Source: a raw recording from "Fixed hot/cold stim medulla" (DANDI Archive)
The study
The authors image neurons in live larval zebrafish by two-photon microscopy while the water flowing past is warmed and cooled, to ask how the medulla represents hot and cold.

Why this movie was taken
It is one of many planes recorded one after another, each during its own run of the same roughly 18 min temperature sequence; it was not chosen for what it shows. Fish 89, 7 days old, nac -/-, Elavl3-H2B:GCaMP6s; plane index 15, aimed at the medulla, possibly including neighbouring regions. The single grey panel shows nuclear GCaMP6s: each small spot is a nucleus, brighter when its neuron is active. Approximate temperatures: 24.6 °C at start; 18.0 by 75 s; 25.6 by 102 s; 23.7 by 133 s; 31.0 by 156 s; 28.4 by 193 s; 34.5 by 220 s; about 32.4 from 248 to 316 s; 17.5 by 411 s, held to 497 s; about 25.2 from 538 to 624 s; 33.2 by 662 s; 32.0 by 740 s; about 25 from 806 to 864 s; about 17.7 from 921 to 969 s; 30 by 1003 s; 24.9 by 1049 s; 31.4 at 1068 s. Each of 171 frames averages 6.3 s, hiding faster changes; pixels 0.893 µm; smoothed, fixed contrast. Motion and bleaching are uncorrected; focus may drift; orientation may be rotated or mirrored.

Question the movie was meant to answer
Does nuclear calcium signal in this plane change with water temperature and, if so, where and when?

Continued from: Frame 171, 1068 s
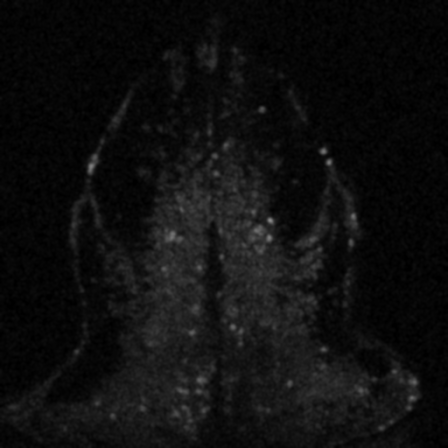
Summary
The medulla receives temperature information through trigeminal and other somatosensory pathways and drives swimming through reticulospinal neurons. Here, many medullary neurons raised nuclear calcium during all three deep coolings (about 38–75, 364–415 and 880–917 s). Each response centred on bilateral ear-level clusters, which rose about 2.3-fold in the first and at least about fourfold in the later two as cells along the midline, laterally and toward the broad end joined.

In both cold holds, much of the population faded within seconds of the water settling (from 421 and 924 s), probably through adaptation or loss of the cooling signal. A smaller bilateral core stayed active to 503 and 974 s, then dimmed on rewarming (515 and 986 s). Slow indicator clearance is therefore unlikely to explain it, and it probably received sustained cold drive.

Two further populations were brief. Paired outer columns of nuclei at the narrow end brightened five- to tenfold in place, both sides together, at 396–421 and 905–924 s. Paired groups beside the midline lit for one or two averages at 528, 635–641 and 993 s, all during warming, with weaker versions at 6 and 144 s. Both may be motor-related.

In warm water most neurons were dim, with modest activity in a few ear-level cells. Focus shifted with the temperature swings and repeatedly exchanged nuclei, especially at the seam tip.

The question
Yes, with limits on the cause. Nuclear calcium changes with temperature most convincingly in the ear-level medulla on both sides, rising during deep cooling and falling on rewarming. The clearest evidence is the in-place recruitment from 371 to 396 s and the falls from 503 to 515 s and 974 to 986 s.

No sustained broad heat response was visible near 31–35 °C. The brief paired groups appeared in several warmings, but also at 6 s in steady water, and in a neighbouring plane of this fish a similar pattern appeared during a steady 25 °C hold. They are therefore better linked to bouts of movement or arousal than to heat itself.

Cold is not separated from swimming or arousal. Cells along the body outline rose and fell nearly in proportion to the core, also in neighbouring planes. Surface cells may respond too, or temperature-dependent fluorescence and focus may inflate the response. Typical medullary tissue was only about a sixth brighter late in the second cold hold than afterward, so uniform indicator brightening is too small to explain the core.

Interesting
1. Transient and sustained cold responses may occur in neighbouring neurons, encoding cooling and cold level separately. Moderately confident: the split repeated in both holds. Test with motion-corrected single-cell traces, varying cooling rate and final temperature independently, while recording the tail, with a calcium-insensitive nuclear label to correct for temperature and focus.

2. Recruitment jumped near 19 °C at 402 and 911 s, together with the paired narrow-end columns. This could reflect a cold threshold or a cold-evoked swim or struggle; the columns favour a motor part, if they are caudal motor or premotor cells. The first cooling reached about 18 °C without the columns, so temperature alone does not decide it. The recurrence is clear; the cause is not. Test with faster volumetric imaging, tail recording, motor-neuron labels and paralysed fish with fictive-swim recordings.

3. Order of recruitment may vary. The lateral rows, possibly sensory ganglion neurons, led the central clusters by about 10–25 s in the second cooling but not in the first or third. Near 25 °C the core responded about equally in the two later coolings, while the lateral rows responded less in the slower one, so cooling rate may matter at the periphery. Low confidence. Test with labelled trigeminal neurons and matched cooling rates.

